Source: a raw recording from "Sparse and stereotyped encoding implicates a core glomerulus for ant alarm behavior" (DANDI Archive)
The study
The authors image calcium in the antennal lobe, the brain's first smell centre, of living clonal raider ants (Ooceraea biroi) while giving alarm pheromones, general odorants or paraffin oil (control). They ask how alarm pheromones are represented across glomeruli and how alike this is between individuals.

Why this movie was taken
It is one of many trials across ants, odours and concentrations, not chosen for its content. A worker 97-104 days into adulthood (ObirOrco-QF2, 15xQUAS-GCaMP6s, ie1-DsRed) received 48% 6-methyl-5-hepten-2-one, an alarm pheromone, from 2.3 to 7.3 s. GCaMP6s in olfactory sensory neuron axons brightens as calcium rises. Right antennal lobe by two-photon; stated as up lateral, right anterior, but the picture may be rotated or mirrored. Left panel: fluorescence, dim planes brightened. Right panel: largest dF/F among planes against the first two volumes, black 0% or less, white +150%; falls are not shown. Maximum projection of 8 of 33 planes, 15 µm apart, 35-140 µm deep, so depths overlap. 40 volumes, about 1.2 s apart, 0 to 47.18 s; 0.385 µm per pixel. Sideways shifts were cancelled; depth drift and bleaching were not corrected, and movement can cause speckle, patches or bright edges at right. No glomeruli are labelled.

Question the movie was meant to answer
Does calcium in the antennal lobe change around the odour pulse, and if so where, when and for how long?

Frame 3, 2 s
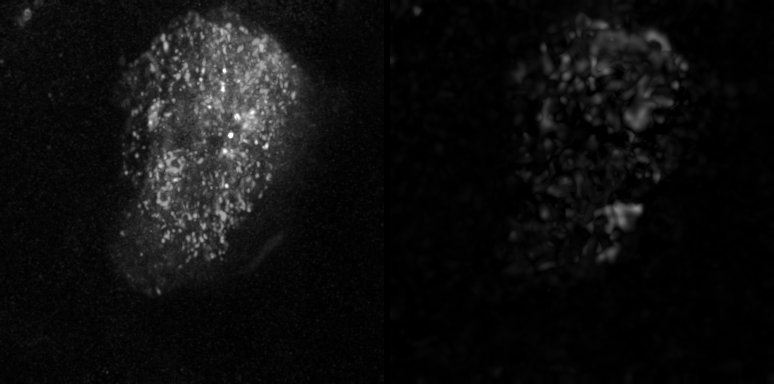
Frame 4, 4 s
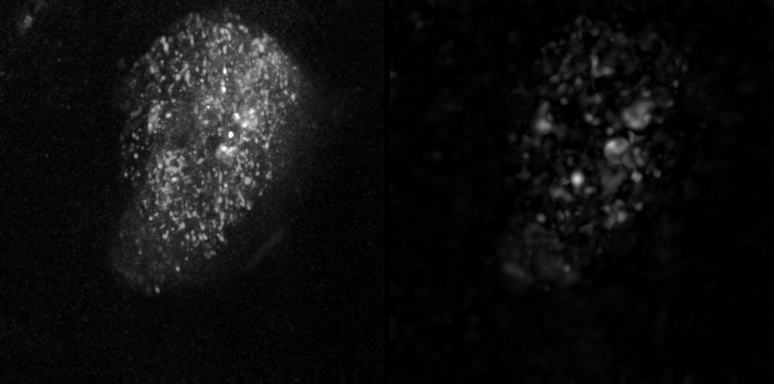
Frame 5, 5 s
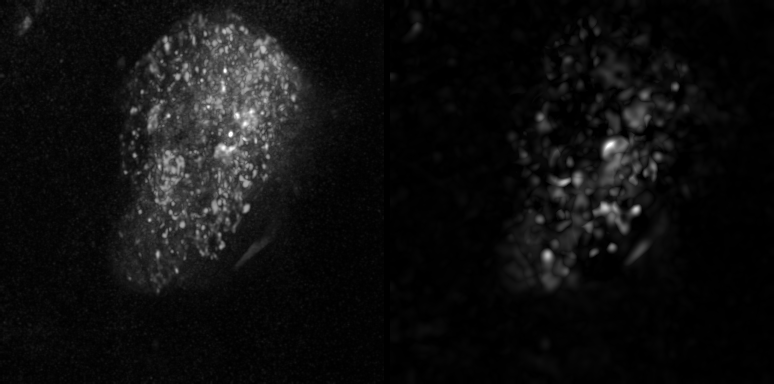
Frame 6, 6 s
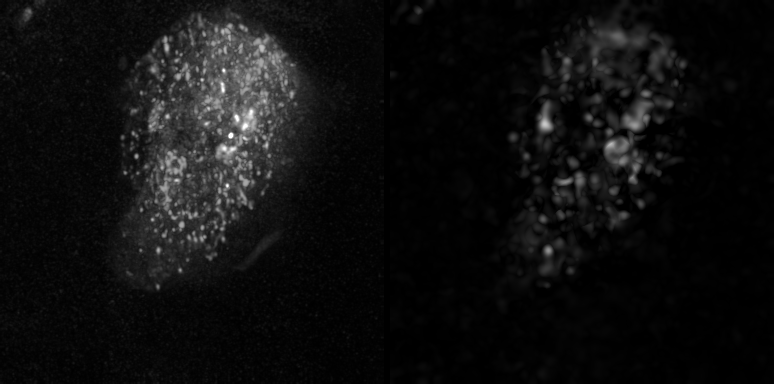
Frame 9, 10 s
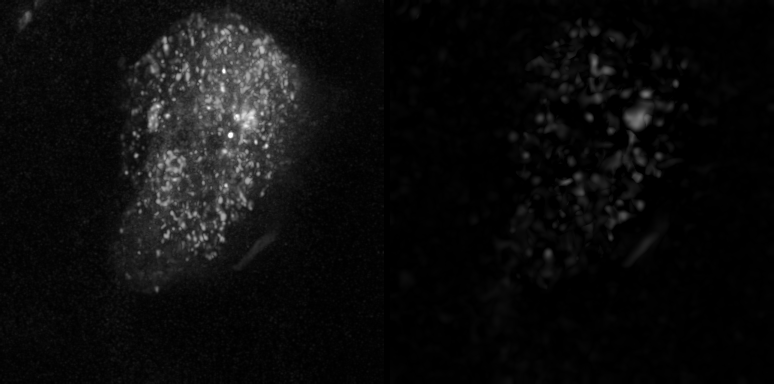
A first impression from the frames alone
Sensory terminals in one region seem to gain calcium stepwise long after the odour, even when similar brain positions are compared. Seen: the arc-shaped rise at the strongly labelled end recurs near 2, 7, 15, 18, 40, 44 and 47 s, so these volumes probably share a similar brain position. Within this set the region is weak at 2 s, clearly raised at 7 s, stronger at 15-18 s, and near the display limit at 40-44 s. The pair at 5 and 38 s, a different position, shows the same direction of change. Established: a sensory response driven only by a 5 s pulse should decay once odour leaves, apart from the slow decay of GCaMP6s. Inference: ketone held in the antennal cuticle or lymph, sensory neuron firing that outlasts the odour, or slow facilitation of presynaptic calcium could produce a ramp. The 2 s volume may also serve as a rough estimate of how much of the rise this position alone produces. Against growth, volumes near the starting position show none from 19 to 34 s.

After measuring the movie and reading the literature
One ant smell-centre spot stays lit after odour
After a five-second puff of an ant alarm scent, one spot in this ant's smell centre brightens slowly over roughly ten seconds and stays bright until the recording ends about 40 seconds later, but in this recording it does not clearly keep climbing, and without a scent-free control the cause is untested.

No trial with paraffin oil alone was available, nor a red reference or the full depth stack, so odour dependence and mechanism are untested. What can be shown is narrower.

In the clonal raider ant, each glomerulus gathers axons of one kind of olfactory sensory neuron. The first reader thought one glomerulus-sized spot kept gaining calcium stepwise long after a 5 s puff of 6-methyl-5-hepten-2-one. The spot is real: it brightens relative to the lobe from about 7 s, is near 1.5 times its start by 15-18 s and is still at 1.35-1.57 in frames 35-40. It exceeds 400 of 400 random patches in each bin after frame 6.

The lobe jumps between depth states and the picture projects 8 planes 15 um apart, so projection and movement could create such a rise and very probably create the steps. I paired each of the first six frames with its structurally most similar later frame. The spot was brighter in 6 of 6 pairs in each of three later bins (+0.40, +0.38, +0.50; random limits at most 0.10), and these pairs were about as alike as early frames are to one another. Movement alone is therefore unlikely.

Continued growth is not supported in this movie: frames 31-40 exceed matched frames 11-18 in 4 of 10 cases, mean +0.04, higher in 31-34 and lower in 35-40. Against me, the repeat trial gains in 7 of 10, +0.10, just above its null limit of 0.08, and clipping of up to a third of pixels could hide growth.

The lasting rise repeats at the same spot in 2 of 2 further trials of this ant, weaker at 3%, although a stricter fit of the 48% repeat leaves little gain over frames 1-2, and the right panel at 3% shows none. In two other ants a comparably placed spot rises slowly in 2 of 2, but a plateau is established in 0 of 2: one drifts, the other returns within random limits. In the latter ant another spot answers quickly and falls from 2.2 to 1.3 in about 11 s, so the indicator is not simply too slow. One propionic acid movie also shows a lasting rise, so residual odour or a general property remains possible.

The source paper could not be opened. A companion treats responses as starting after frame 5 and reports one slowly declining response. Long receptor activity after a brief odour, up to about 220 s, is known in flies. What is left is one new case of a known kind.

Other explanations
1. Depth drift alone. FOR: spot brightness follows the depth state (r=0.75 with the first structural component); planes are 15 um apart; item (d). AGAINST: equal-quality matched pairs, 6 of 6, in the main movie; same place in 2 further trials. About 12% as the whole cause; it very probably makes the apparent steps.
2. Real progressive growth to 44 s. FOR: items (a), (b), frames 31-34, and clipping could hide growth. AGAINST: 6 of 6 frames from 35 to 40 are below their matched mid frames. About 12%.
3. Odour lingering in the line or on the antenna. FOR: a second odour also gives a lasting rise. AGAINST: in 1 ant the same odour gave a brief response elsewhere in the lobe; but a more sensitive glomerulus could still sense residue. Not excluded; about 35% as a contributor, compatible with the best explanation.
4. Slow indicator decay alone. AGAINST: in 1 ant the brief spot falls from 2.21 (6 s) to 1.29 (17 s). Under 5%. That spot later reads 1.23-1.29 again at frames 36-37.
5. Non-odour cause (air switch, spontaneous change). Untested without oil; about 10%.

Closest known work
Nearest opened: PMC4735300. Same: a brief odour can leave an insect olfactory receptor neuron active long after, odour-specifically (methyl propionate, tonic for nearly 220 s after 0.5 s). Differs: Drosophila electrophysiology, Or42b; no ant, no alarm pheromone, no axon calcium. 
PMC11265976 (opened): same ant line, imaging and stimulus; PG_b response to 3-hexanone declines more slowly in old ants. Differs: other odours, no position control.
PMC5960692 (opened): fly sensory axons show on, off and prolonged calcium responses (medians 25, 44, 27%). Differs: example responses reach baseline within 20 s.
PMC4994068 (opened): intense odour causes sustained firing in the fly antenna, sharpened at the terminals. Differs: here the axon signal itself lasts.
PMC10334690: source, could not be opened.
Left as new: only the case, a lasting axon signal to 6-methyl-5-hepten-2-one at one spot of one ant.

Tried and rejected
Arc-shaped rise as a position marker: crude; replaced by correlation of fine structure outside the spot. Right panel alone: it swings 57-207 with depth state and clips. Linear trend with position covariates: positive but driven by onset. Central patch as a second lasting response: no matched gain (-0.08 to -0.20). Ring at (207,177) in rec_15992496: no matched gain. Plateau in rec_16003914: cannot be separated from drift. My first wording that the rise lasts in 4 of 5 movies: withdrawn.

